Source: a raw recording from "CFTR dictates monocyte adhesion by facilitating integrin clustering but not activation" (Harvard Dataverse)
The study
The authors ask how the cystic fibrosis channel CFTR affects monocyte adhesion and the integrins behind it. These flow-chamber recordings cover three experiment days, with or without the chemokine CCL2 and with 0, 10 or 50 µM CFTR inhibitor.

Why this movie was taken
It is one field of the CCL2 plus 50 µM inhibitor condition. 'Rolling' names the assay, not each cell's behaviour. Monocytes (source not recorded for this assay; human blood monocytes elsewhere in the study) are in a chamber that the paper describes as coated with P-selectin and ICAM-1. Inhibitor compound and timing are not recorded; no addition during the movie is recorded. Greyscale is transmitted light with DIC-like relief; integrins are not labelled. Dark bands at top and bottom appear to be the channel walls. Flow is right to left (inferred from motion); shear stress and time since perfusion began are unknown. 512 x 512 px, about 0.97 µm per pixel (inferred). Every third of 600 raw frames is shown: 200 frames, 0.3 s apart, 0 to 59.7 s, timed from the authors' sheets, so fast cells may be hard to follow. No registration or shading correction.

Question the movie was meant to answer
How do monocytes given CCL2 and 50 µM CFTR inhibitor move on or attach to the surface under flow?

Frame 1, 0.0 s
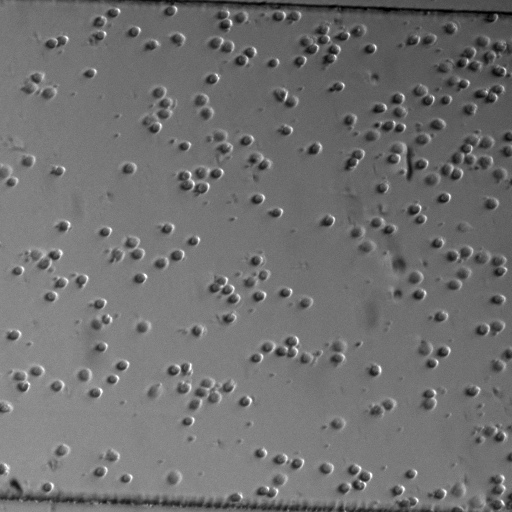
Monocytes are being carried over a floor coated with P-selectin and ICAM-1, a stripped-down version of an inflamed vessel wall. In other work, PSGL-1 on the leukocyte forms fast, short-lived bonds with P-selectin, so the cell tethers and rolls. CCL2 then signals through CCR2, a Gi-coupled receptor, and inside-out signalling through talin and kindlin switches β2 integrins such as LFA-1 to a state that grips ICAM-1, turning rolling into arrest. The experiment asks whether this sequence still works when the anion channel CFTR is inhibited; this field alone, without its controls, cannot say how much the inhibitor changes.

At the start, many monocytes are already at or near the floor, singly and in small clusters, and they are more crowded toward the upper part of the upstream side. Nearly all are compact and round, about 12 µm across, with no clear flattening or spreading. Sharp cells probably lie in the focal plane near the substrate, while paler, softer ones may sit slightly above it or differ in size or condition. The small particles beside some cells could be platelets or debris. A round outline fits rolling, firm arrest or simple settling equally well, so only movement over the next frames can separate them.

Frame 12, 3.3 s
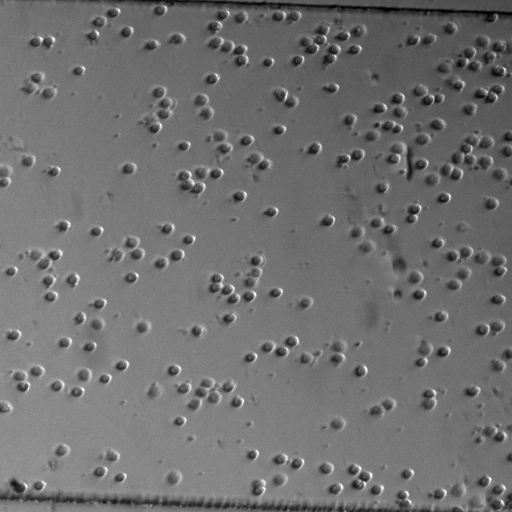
The monocytes separate into two behaviours: most hold their place under flow, while a sizeable minority roll downstream. Many rollers cover about 8–18 µm in 3.3 s, roughly 2–5 µm/s. Such slow travel suits P-selectin bonds forming at the leading edge and breaking at the trailing edge. Stationary cells are probably held by integrin–ICAM-1 bonds, though selectin bonds alone could cause pauses.

Bonds also form and fail here. A sharp monocyte stays lodged against a stationary pale cell until 1.5 s, jumps about 16 µm round it by 2.1 s (near 27 µm/s), then slows to about 6 µm/s, so a brief loss of grip or of the obstruction was probably followed by new tethers. Between 0.6 and 1.2 s a new monocyte appears on the downstream side and then creeps along, as expected if a faster cell was caught. In the lower middle, a cell pressed against a neighbour stays until about 2.7 s, then is gone by 3.3 s, probably released.

The pale, soft cells barely move, so they are probably attached rather than drifting above the floor; slight flattening could explain their look.

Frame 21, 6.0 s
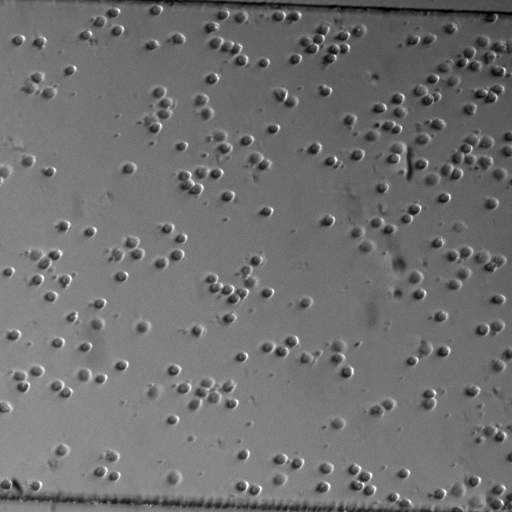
Rolling continues, with uneven speeds that suit a changing number of adhesive bonds. Many moving monocytes cover 5–16 µm in 2.7 s. The one that had burst past its pale neighbour is braked again, now rolling at only about 3 µm/s with nothing touching it, so new P-selectin tethers probably hold it. Near the lower wall, two touching monocytes part: one advances about 16 µm while its partner creeps about 4 µm, so cells in nearly the same flow are held differently.

Some rollers slow. One left of centre covers most of its 10 µm by 4.8 s, then barely advances as it closes on a fixed monocyte; fresh P-selectin bonds, CCL2-activated integrins or the neighbour itself could add the drag. On the lower downstream side, another rolls up to a stationary monocyte and nearly stops from about 4.8 s. The neighbour may block it or shelter it from flow, so this need not mean integrin arrest.

Most clustered and pale cells stay put, supporting attachment, although one pale upstream cell creeps about 4 µm. No cell clearly spreads.

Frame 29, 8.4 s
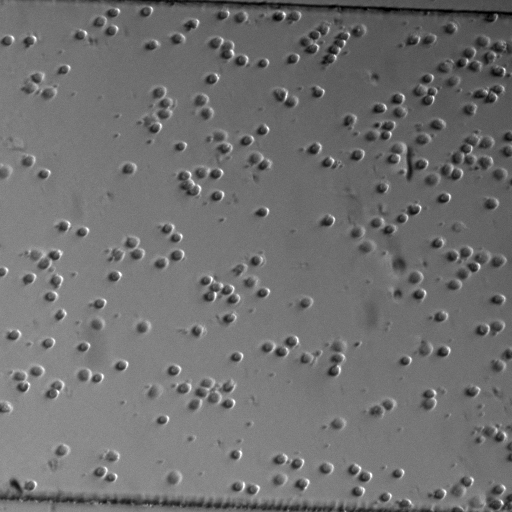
Neighbouring monocytes are shaping how rollers move. In the central cluster, a cell that had been held at the rim lets go after 6.3 s as another rolls up to it. It covers most of its roughly 22 µm path by 7.2 s, near 20 µm/s, then only creeps once it meets the next attached cell, while the follower settles into the vacated spot. Contact probably broke a few weak bonds, so that pause was not firm arrest. The slowing could come from blocking, sheltered flow or cell-to-cell bonds; in neutrophils, L-selectin on one cell can bind PSGL-1 on another.

Near the lower downstream side, a monocyte slips around a stationary partner, advancing about 9 µm by 7.2 s and then about 4 µm.

Isolated rollers still cover roughly 9–12 µm, and one near the upper wall about 19 µm. Most other cells, including nearly all the pale ones, hold position, consistent with stronger adhesion, although this cannot identify integrins as the anchor.

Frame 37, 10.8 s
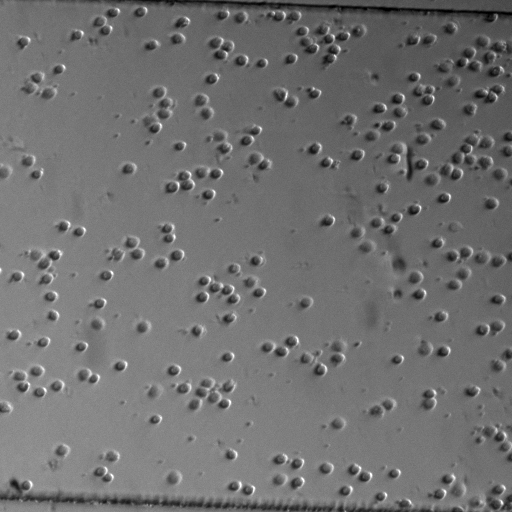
The monocytes are still rolling rather than settling into uniform arrest, and some lose their grip completely. An isolated monocyte near mid-field disappears during this interval, as does a sharp one beside a pale cell in the crowded upstream area. No slow path leads away from either site, so their last bonds probably broke and the free stream carried them off.

Left of centre, a monocyte resting on a small cluster slips around its neighbour, covering about 12 µm between 8.7 and 9.3 s (near 20 µm/s), then slows to roughly 5 µm/s once clear. This burst probably reflects losing bonds or an obstructing contact, and the slowing suggests that new P-selectin tethers formed. Near the upper wall, a row of touching cells also breaks up as one member moves about 10 µm downstream.

Other rollers advance about 7–18 µm. Most pale and clustered cells stay put, and none clearly spreads. CCL2 has therefore not made adhesion uniformly firm here, but without controls this cannot be attributed to CFTR inhibition.

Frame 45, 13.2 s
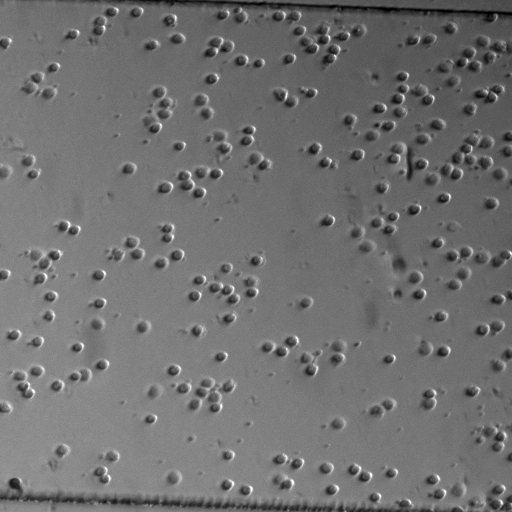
Short-lived tethering still drives much of the motion: monocytes pause on neighbours, then slip free. Toward the lower downstream side, a small sharp cell stays lodged against a stationary pale monocyte until about 12.3 s, squeezes around it by 12.9 s, then jumps about 14 µm in 0.3 s (near 45 µm/s) and sits just downstream. A roller closing in from upstream does not touch the pair, so a push is not needed. Probably the last bonds or the obstruction gave way. The pale cell resists, supporting stronger attachment.

That approaching roller is itself a release: it had stood alone and almost still since the start, then covers about 18 µm in this interval at up to about 20 µm/s. Stillness without a neighbour is therefore not proof of firm arrest.

In the central cluster, several outer monocytes creep 4–8 µm while their inner neighbours hold, so clustering alone does not mean shared firm adhesion. Elsewhere, most single rollers cover about 5–15 µm (2–6 µm/s), and one stops at an obstacle on the lower wall, which looks like mechanical trapping rather than integrin arrest.

Most other cells hold position and stay round, with no visible spreading.

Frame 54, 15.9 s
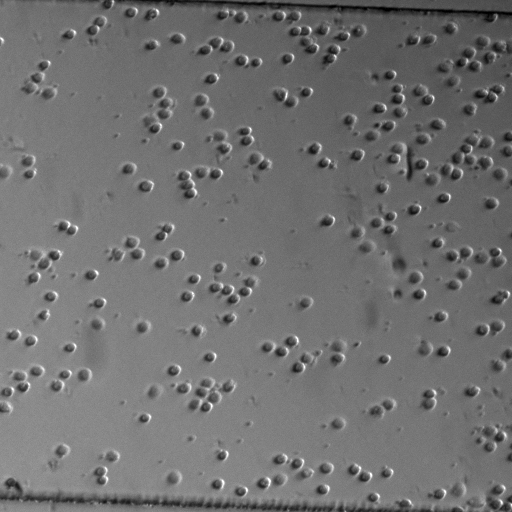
The monocytes still hold on by reversible bonds, and contact with an attached cell again comes just before release. On the lower downstream side, a roller advances about 11 µm by 15.0 s (near 6 µm/s) and touches a stationary pale monocyte, then is gone by 15.6 s. The pale cell stays put and no slow path leads away, so the roller probably detached. Riding up on its neighbour may have lifted it away from P-selectin and into faster flow, though bonds could also have failed by chance.

The opposite outcome also occurs. Close by, another monocyte slides past its partner and keeps rolling, covering about 21 µm at a fairly even 8 µm/s, so enough tethers must have re-formed. Near the lower wall, a sharp cell leaves a pale one, which holds, and a cell absent earlier now sits just upstream, probably newly caught.

Isolated rollers mostly cover 9–19 µm. Pale and many clustered monocytes remain fixed and round, so stable attachment and rolling persist side by side, with no visible spreading.

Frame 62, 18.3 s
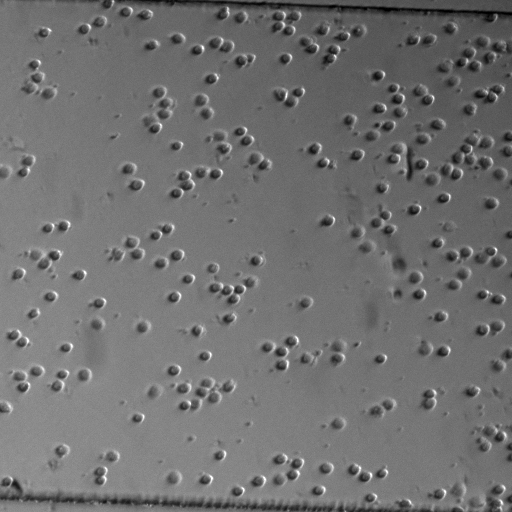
The monocytes' grip is still renewable: several slip around an anchored neighbour in a quick burst, then are slowed again instead of being lost. On the downstream side, the upstream member of a touching pair barely moves until 16.2 s, covers about 15 µm by 16.8 s (near 25 µm/s), then creeps at about 4 µm/s while its partner stays fixed. A cell at the rim of the lower cluster does much the same from 16.8 to 17.4 s, but then almost stalls just downstream of its neighbour. New P-selectin tethers probably catch both; shelter from flow or contact with the neighbour could explain the stronger slowing of the second. Near the upstream edge, another touching pair separates as one cell passes its nearly stationary partner.

The same burst occurs without any neighbour: near the upper wall, an isolated cell barely moves until 16.5 s, jumps about 17 µm within 0.3 s (near 55 µm/s), then rolls on at about 5 µm/s. Its few bonds probably failed together and were then replaced.

Other isolated rollers mostly cover 8–15 µm. Others roll up against attached cells, renewing the clusters. Pale cells mostly hold, still round, so there is no clear shift toward general arrest or spreading.

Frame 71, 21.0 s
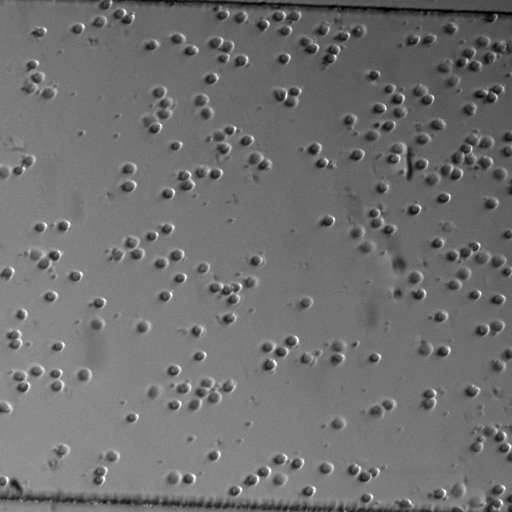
Selectin-like rolling now looks fairly steady: several isolated monocytes keep moving at nearly constant speed instead of pausing and jumping. Two on the downstream side advance about 11 µm each in small, similar steps (near 4 µm/s), and others cover 8–9 µm. Probably several P-selectin bonds share the load, so each one that breaks at the rear is replaced before the cell is freed. If CCL2 is activating integrins on these cells, it has not yet stopped them.

Contacts still turn over. Near the upper wall, a small monocyte passes its anchored partner and ends about 26 µm from its starting point, while cells leave the rims of two lower clusters, advancing about 10–12 µm as their neighbours hold. Near the lower wall, a roller travels 16 µm and comes to rest beside a fixed pale cell; blocking or shelter could explain that stop. I see no clear detachment into the stream, and the pale cells remain anchored and round.

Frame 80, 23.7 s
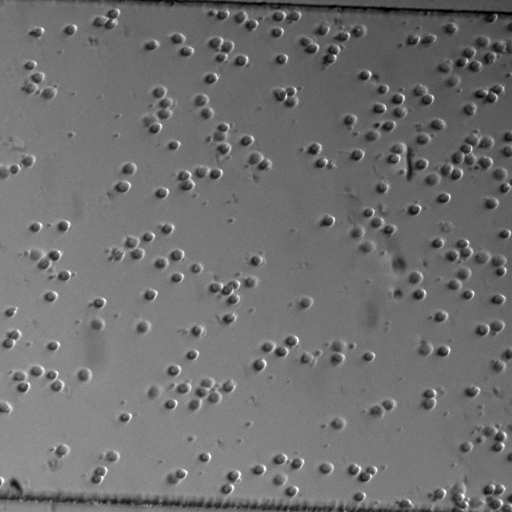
The rolling monocytes keep an even pace, yet each has its own speed. On the downstream side, three isolated rollers advance about 14, 9 and 7 µm in small, similar steps (near 5, 3.5 and 2.5 µm/s). That suits P-selectin bonds being replaced as they break, with each cell's speed probably set by how many bonds it carries, although cell size and local flow also matter.

Anchorage is not limited to the pale monocytes: many sharp, isolated cells do not move either. They have no neighbour to block or shelter them, so stronger adhesion, perhaps integrin–ICAM-1, is more likely, though a dense patch of P-selectin could do the same.

Near the lower wall, the sharp monocyte beside a fixed pale cell shifts about 9 µm and now overlaps it, so that stop was temporary. Elsewhere, a roller covers about 17 µm before reaching a neighbour near the upper wall, and extra cells appear by the lower wall upstream, their origin unclear. No cell clearly spreads.

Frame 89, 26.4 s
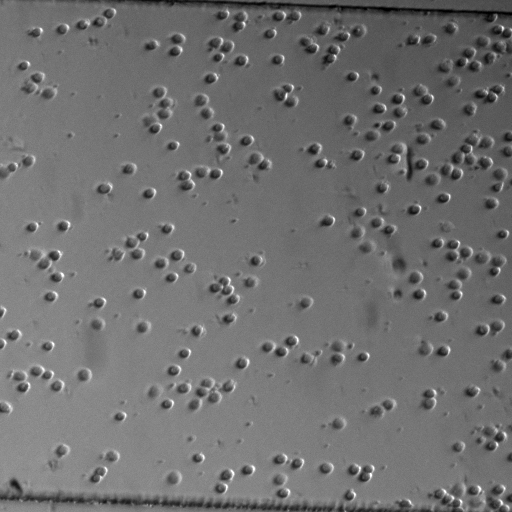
The monocytes' contact stops remain reversible, and one now ends in apparent loss. Near the lower wall, the sharp cell that had come to overlap a fixed pale monocyte is gone by 24.3 s, with no slow path leading away, so its last bonds probably failed. Its pale partner holds. In the central cluster the opposite happens: a monocyte slides about 10 µm around its neighbours by 24.6 s, then stays lodged among them, where blocking, shelter or new bonds could all hold it.

Near the upper wall downstream, one member of a compact trio slips round its anchored neighbour: it works under that cell by 24.6 s, jumps about 15 µm in 0.3 s (near 50 µm/s), then rolls at about 5 µm/s, ending some 27 µm from its start. The anchored cell hardly moves and the third creeps about 4 µm, so the group becomes a chain. Neighbours in similar flow are therefore held by very different amounts of adhesion, not bound as a unit.

Isolated rollers cover 8–17 µm (3–6 µm/s), mostly in even steps, consistent with steady P-selectin bond turnover. Many others stay fixed and round, with no visible shift toward general arrest or spreading.

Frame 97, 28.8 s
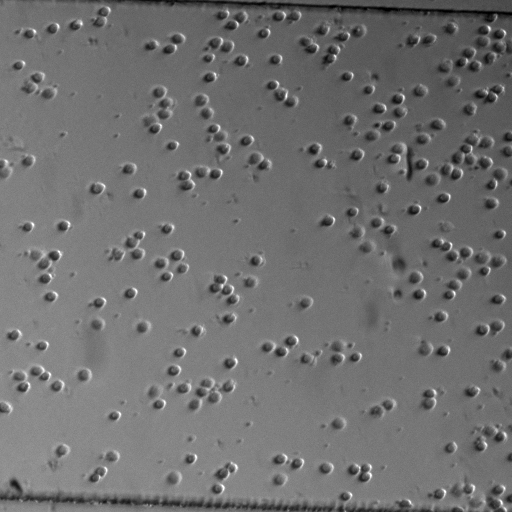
The monocytes still show both fates of a weak grip, recapture and loss. In the upper mid-field trio, one cell stays close until 27.9 s, slips most of its 15 µm by 28.5 s, then sits just downstream while its partners hold; new P-selectin tethers probably slowed it. By contrast, two sharp monocytes disappear from beside fixed pale ones, one near the lower wall and one in the crowded upstream area, with no slow path leading away. Their bonds probably failed, while the pale cells remained anchored.

One isolated roller slows without touching a neighbour, from about 7 µm/s to 3 µm/s after 27.3 s. Added bonds, either P-selectin or CCL2-activated integrin, or a denser patch of ligand could do this. On the downstream side, another advances 12 µm, then stalls against a cluster by 28.5 s, where blocking or shelter is enough.

Other isolated rollers keep their even 3–4 µm/s pace, and no cell visibly spreads.

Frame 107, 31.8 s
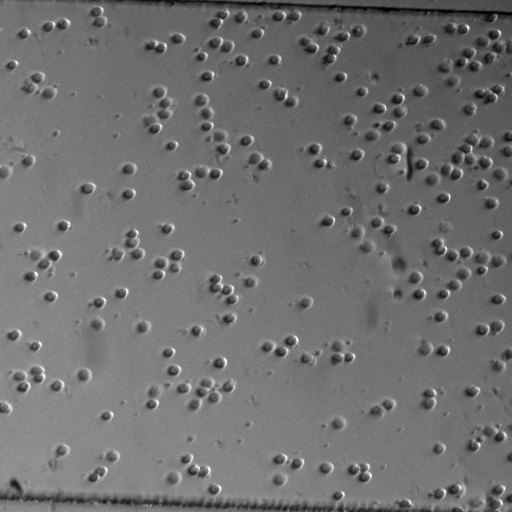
A touching pair of monocytes near the lower wall briefly loses its grip and is caught again. The pair barely moves until 29.1 s; by 29.4 s its leading cell sits about 11 µm farther downstream and the two lie more in line with the flow, after which they roll on in contact at about 6–7 µm/s. Either both cells jumped together (near 40 µm/s), or the upstream one slipped past its partner; at this frame spacing the movie cannot say which. Probably several bonds to the floor failed and new P-selectin tethers on either cell slowed them. Staying in contact would fit cell-to-cell adhesion, perhaps L-selectin with PSGL-1, but similar drag on each cell could also keep them side by side.

Elsewhere, contacts change one cell at a time. Near the upper wall, one monocyte passes its anchored partner and ends about 15 µm on, while another upstream travels about 20 µm and stops against a fixed pale cell, where blocking or shelter is enough.

Isolated rollers cover about 6–14 µm in even steps, and I see no clear loss into the stream. Many pale and sharp cells hold, still round, so rolling and stable attachment continue side by side.

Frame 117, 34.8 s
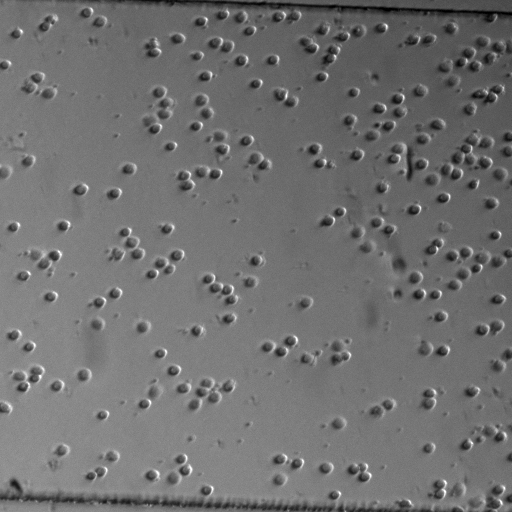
The monocytes' rolling bonds can fail without a neighbour's help. An isolated roller toward the lower downstream side advances about 13 µm at a steady 5 µm/s, turns faint at 34.2 s and is gone by 34.5 s. No cell touches it, so its last P-selectin bonds probably broke by chance as it rolled. Contact is therefore not required for loss, and steady rolling does not guarantee continued adhesion.

The in-line pair near the lower wall also comes apart at a fixed pale monocyte: the trailing cell swings round its partner, rides over the pale cell by 33.6 s and ends about 20 µm beyond it, while the partner follows slowly. Any bond between them was thus weak or brief. Near the upper wall, a roller works past an anchored cell, looks blurred at 33.0 s as if lifted, and is sharp again by 33.3 s about 45 µm downstream (near 150 µm/s), where it slows to a few µm/s. It was probably released close to the floor and re-tethered at once.

Other rollers cover 7–18 µm. Many pale and sharp cells remain fixed and round, with no visible spreading.

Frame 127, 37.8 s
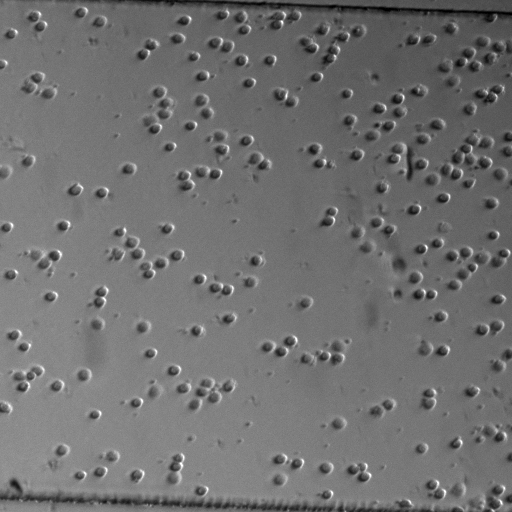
The monocytes' contact points again act as both release and braking sites. In the left-centre cluster, a cell perched on an anchored neighbour barely moves until 35.4 s, then jumps about 14 µm in 0.3 s (near 50 µm/s). It slows at once to about 3 µm/s, lodging between that neighbour and another cell. New P-selectin tethers or simple blocking could stop it. By contrast, a monocyte at the end of the central chain is gone by 36.3 s, with no slow path leading away, so its bonds probably failed.

Not every contact slows a roller: just downstream, a monocyte moves about 14 µm onto a fixed partner at a fairly even 4–5 µm/s, as if enough tethers persist. A nearby isolated roller covers 10 µm in small steps.

Near the upper wall, a new cell appears against an anchored one, its origin unclear. Most pale cells and many sharp ones hold, still round.

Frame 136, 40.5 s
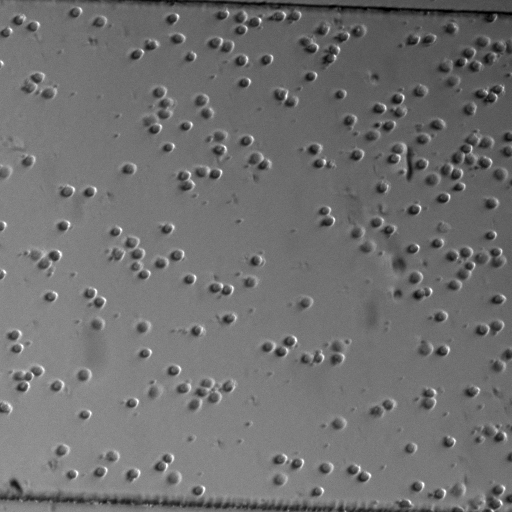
Attached monocytes are now being passed gradually, without the bursts seen at many earlier contacts. In the left-hand vertical pair on the downstream side, one cell advances about 12 µm at roughly 3 µm/s, then 5–6 µm/s after 39.0 s, while its partner holds. Near the lower wall, two touching sharp cells slide about 10 and 14 µm past a fixed pale monocyte, mostly in small steps. Enough P-selectin tethers probably persist or re-form to keep the moving cells near rolling speed, whereas the earlier jumps probably followed briefer losses of grip.

The other outcome continues: one member of a trio near the lower wall is gone by 40.5 s, with no slow path leading away, so it probably detached while its two partners held. Near the upper wall, a cell leaves its anchored neighbour and ends about 21 µm downstream, still at the floor.

Isolated rollers mostly cover 5–12 µm. Most pale and many sharp cells stay fixed and round, so there is still no general shift to arrest or spreading.

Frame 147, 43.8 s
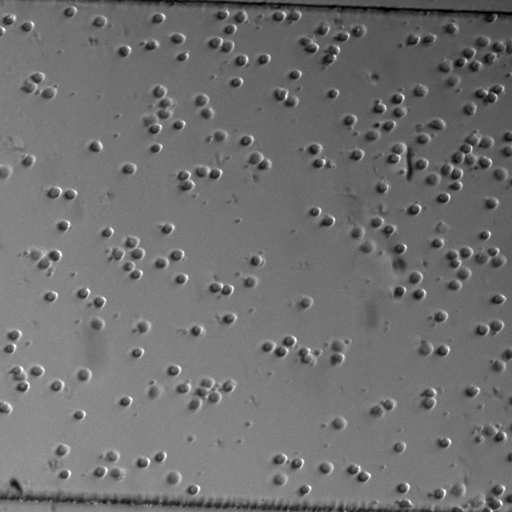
One monocyte goes through the whole cycle of release, near-free travel and recapture. In the upper left-centre, a sharp cell that had held beside a fixed pale partner since the start shifts away at 41.1 s, looks blurred at 42.0 s as if lifting off the floor, and is gone from that place at 42.3 s. In that same frame a blurred cell appears about 90 µm downstream, sharpens, advances another 16 µm or so by 43.2 s and slows to about 3 µm/s. Almost certainly it is the same cell, which would have travelled at about 300 µm/s, roughly a hundred times rolling speed, before new P-selectin tethers caught it. Some earlier disappearances may likewise have ended in recapture farther on. Even some 40 s of stillness was therefore not permanent arrest here.

Bursts do not need contact: on the downstream side, an isolated roller nearly pauses, jumps about 9 µm between 42.0 and 42.6 s, then resumes rolling close behind another. Too few bonds at that moment could explain this.

Upstream, a monocyte passes its anchored partner, ending about 26 µm on. Other rollers cover 7–15 µm, while most pale and many sharp cells hold, still round.

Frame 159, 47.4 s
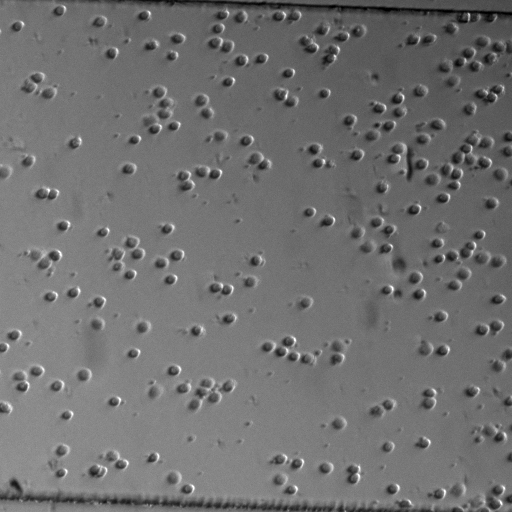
Unequal rolling speeds are now bringing moving monocytes together, so contacts form without an anchored cell as an obstacle. On the downstream side, a trailing roller covers about 17 µm while the one ahead covers 11 µm, and they touch by about 46.8 s, both still moving. Probably the leader carries more P-selectin bonds or the follower fewer; contact alone need not mean cell-to-cell adhesion.

Near the lower wall, a sharp monocyte in mid-jump looks pale and blurred for a moment at 43.8 s, then is sharp again against a slower cell by 44.1 s and climbs over it by 47.1 s. Its paleness is brief lift or motion, unlike the lasting pale look of the fixed cells, so it is no exception to their anchorage.

Release continues at contacts. In the central group, one cell slips about 11 µm off its partner and lodges in the gap to the next cells. Near the lower wall upstream, a sharp cell that had held beside its partner since the start creeps and then swings about 10 µm round it by 47.1 s, so long stillness is not always firm arrest. At the lower downstream edge, another leaves a trio at about 20 µm/s and passes out of view.

Isolated rollers mostly cover 6–14 µm, the fastest about 20–22 µm (6 µm/s). Many other cells remain fixed and round.

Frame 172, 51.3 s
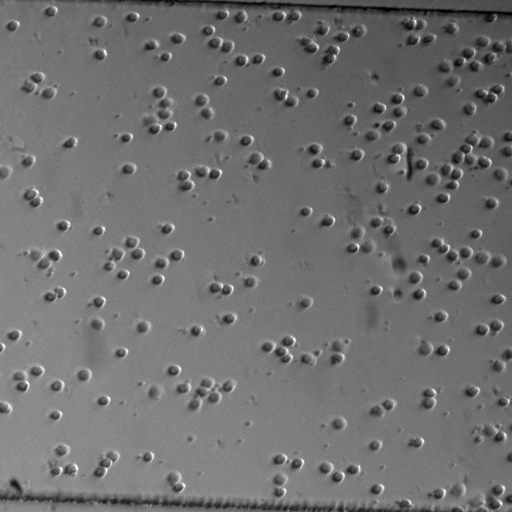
The moving monocytes can stay in contact and turn around each other while both keep rolling. In the downstream pair that met earlier, the trailing cell advances about 16 µm against the leader's 10 µm and, between 49.2 and 50.1 s, swings round to its side without being lost. Both probably still hold floor tethers. The contact slides, so any cell-to-cell bond is either weak or able to pivot.

Anchored cells remain unmoved by passing traffic: upstream, a sharp monocyte travels about 33 µm around a fixed pale one. On the lower downstream side, one of an overlapping pair separates, covers about 17 µm by 49.2 s and then slows to roughly 3 µm/s, as new P-selectin tethers would allow. By the upper wall, two touching cells break away together after 48.6 s and move in two bursts separated by a slow stretch, ending 45–50 µm on by 50.1 s and still side by side. They stay visible throughout, so they probably slip near the floor with partial tethers rather than entering the free stream.

Isolated rollers mostly cover 5–15 µm. Many pale and sharp cells hold, still round, so adhesion remains mixed under CCL2 and inhibitor.

